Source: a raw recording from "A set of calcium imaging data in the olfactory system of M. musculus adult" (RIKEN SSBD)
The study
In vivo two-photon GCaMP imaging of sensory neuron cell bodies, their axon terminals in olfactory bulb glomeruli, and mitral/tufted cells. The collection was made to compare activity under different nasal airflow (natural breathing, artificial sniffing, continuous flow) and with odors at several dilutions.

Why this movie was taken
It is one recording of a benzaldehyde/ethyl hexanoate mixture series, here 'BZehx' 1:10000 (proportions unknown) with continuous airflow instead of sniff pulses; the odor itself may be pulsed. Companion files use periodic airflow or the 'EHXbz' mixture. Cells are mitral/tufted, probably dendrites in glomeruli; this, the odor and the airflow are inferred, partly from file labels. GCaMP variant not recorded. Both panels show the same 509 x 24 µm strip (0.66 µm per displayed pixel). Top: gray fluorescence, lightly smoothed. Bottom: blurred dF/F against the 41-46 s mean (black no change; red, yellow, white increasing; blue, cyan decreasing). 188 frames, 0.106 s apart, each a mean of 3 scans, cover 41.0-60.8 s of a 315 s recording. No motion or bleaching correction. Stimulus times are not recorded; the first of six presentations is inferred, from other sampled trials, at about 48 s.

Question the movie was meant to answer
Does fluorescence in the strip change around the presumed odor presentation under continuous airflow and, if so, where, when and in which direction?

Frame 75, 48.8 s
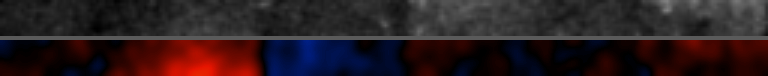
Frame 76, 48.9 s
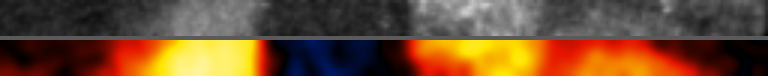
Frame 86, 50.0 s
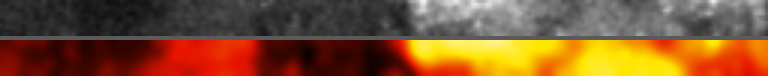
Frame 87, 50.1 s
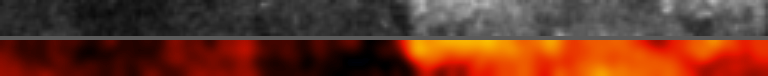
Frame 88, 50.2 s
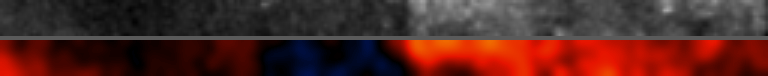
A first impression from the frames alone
Adjacent responders change in opposite directions across the response: one adapts while the other builds. Seen: the first responder is the most strongly elevated zone at 48.9 s but is much weaker at 49.5 and 50.0 s. The neuropil beyond the central zone starts moderate at 48.9 s and is stronger at 50.0 s, while the central zone stays high. The earliest responder therefore adapts fastest and later undershoots deepest. Inference: glomeruli may differ in adaptation of their sensory neurons, in presynaptic inhibition, or in affinity for the two mixture components. One component arriving or clearing sooner would produce the same reversal. A single shared concentration time course with fixed gains does not readily explain it.

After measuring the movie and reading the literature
Opposite trends are mostly a 0.1-second lag
Two odor-responding patches in a mouse's smell centre seemed to change in opposite directions, but in this movie both give a similar two-pulse response with one about a tenth of a second ahead, so three still frames caught them at different points of the wave; the first patch also weakens at its second pulse, but not in every recording.

First, what the tests could not settle. Each movie has one presentation, so random variation in peak ratios, the reader's own refutation condition, is untested, and no cause could be tested.

The three sampled values are right, but the trend drawn from them is not. Every frame together shows that the odor evokes two pulses about 0.63 s apart, under nominally continuous airflow. Zone B, the first responder, crests at 49.05 and 49.68 s; zone E, beyond the central zone, at 49.15 and 49.79 s. The first still caught B near its crest and E on its rise. The last caught both falling, E later and so higher. E's two crests are equal here (1.005 +/- 0.020), and E builds by peak in 0 of 4 movies. B and E are not neighbours.

B leads E in 4 of 4 movies. A delayed, scaled copy of B reproduces E well in the two continuous-flow movies (R2 0.92 and 0.97, against about 0.65 without delay), less well in movie 24 (0.83) and poorly in movie 22 (0.45). Lag therefore accounts for most of the apparent reversal in the movie asked about, not for every recording. It is constant within zones, so three-scan averaging and scan order did not make it; the sparse sampling of stills, an excerpting effect, made the apparent opposite trend.

Some of the finding survives. B's second peak is 14% lower than its first, beyond noise and unsaturated. By area B weakens more than E in 3 of 4 movies, and in movie 22 the difference is large. Movie 23 goes the other way, with B's second peak larger. The right edge, F, does build here (1.37 +/- 0.15), but it was silent at 48.9 s, so it is not the zone described, and the companions do not establish it.

B falls below baseline after the odor more than E in 4 of 4 movies. In 2 of 2 periodic movies its sniff-locked signal almost vanishes and then recovers, consistent with post-odor suppression and not with bleaching. Sensory adaptation, inhibition and component timing remain untested. B weakens more under the BZehx label in both flow modes, a lead from four presentations only.

None of this is new in kind. PMC8059884 is nearest: adapting and facilitating glomeruli side by side over successive inhalations. Glomerulus-specific latency is in PMC6397951, and suppression of responding glomeruli after odor in PMC13066794. The record has no paper; the probable source, Iwata and colleagues 2017, was found only as a citation, so whether it plots these traces is unknown.

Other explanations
1. Stable glomerulus-specific adaptation, B fast and E building (8%). For: B weakens by area relative to E in 3 of 4 movies, and strongly in movie 22. Against: E builds by peak in 0 of 4; B's second peak exceeds its first in movie 23. A weaker form, B adapting more without E building, is quite possible (about 35%, and compatible with the lag).
2. Mixture components differing in arrival, clearance or affinity (15%, can coexist). For: B's area ratio is lower under BZehx (0.57, 0.31) than EHXbz (0.81, 0.62); F passes 4 SD only under BZehx. Against: B leads E under both labels; four single presentations; proportions unknown.
3. Presynaptic or lateral inhibition curtailing B: not separable from 1 or 2. For: undershoot and lost sniff-locking. Against: no input recording or drug; PMC8059884 finds MT suppression nearly always accompanied by suppressed glutamate input.
4. Clipping, motion or bleaching for B and E (under 5%): no gray saturation in B or E, recovery after undershoot, repetition on the strip. No motion tracking was done. C is not a perfect control: it has spontaneous events and rose 0.076 at 49.47 s in movie 23.
5. Averaging or scan order (under 5%): three-scan means limit timing to about 0.1 s sampling and round the peaks, but apply to all zones alike; lag does not track row or column within a zone.

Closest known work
Nearest: PMC8059884 (passages read). Same: glomerulus-specific latency, and adapting, facilitating or suppressive changes over successive inhalations, with adapting and facilitating glomeruli in one field. Differs: mainly a glutamate sensor, more inhalations, single odorants. Left as new: only the mixture, the label and this strip; nothing new in kind.
PMC6397951 (passages read): onset latency set mainly by glomerulus within a ~150 ms window; matches the B-E lag, but juxtaglomerular cells.
PMC6597857 (passages read): MTC GCaMP6f, diverse latencies and durations; single inhalations.
PMC8578712 (passages read): blocking multisynaptic excitation reduced adaptation; GABA-B block changed gain, not inhalation-linked timing of glutamate signals.
PMC13066794 (passages read): suppression of ON-responding glomeruli after odor offset; 5 s odors.
PMC7378796 (passages read): sniff-locking and its literature.
PMC4585128 (not opened; search abstract): habituation after 30 s odor.

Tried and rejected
E building: rejected by peak in 4 of 4 and by area in 4 of 4 (spline area ratios 0.84, 0.77, 0.87, 0.77). Lag plus fixed gain as a full account of all movies: rejected, it fails in movie 22. Gamma 1.25, 0.8 or 1.0 leaves main B at 0.86-0.89 and E at 1.005. Fixed-window areas were replaced by trough-split areas, because B leads; the second area clips negative values and so may slightly favour B. Undershoot z-scores in periodic movies were only -1.5 and -1.7 because the SD contains the sniff rhythm; three-sniff-cycle blocks replaced them. Clipping as the whole reason D stays high: rejected, as unclipped D pixels do the same. Percent dF/F is not compared across zones, since offset is unknown. Peak threshold of 4 SD missed B's second periodic peak. Periodic ratios carry errors of 0.11-0.28 from the sniff rhythm.

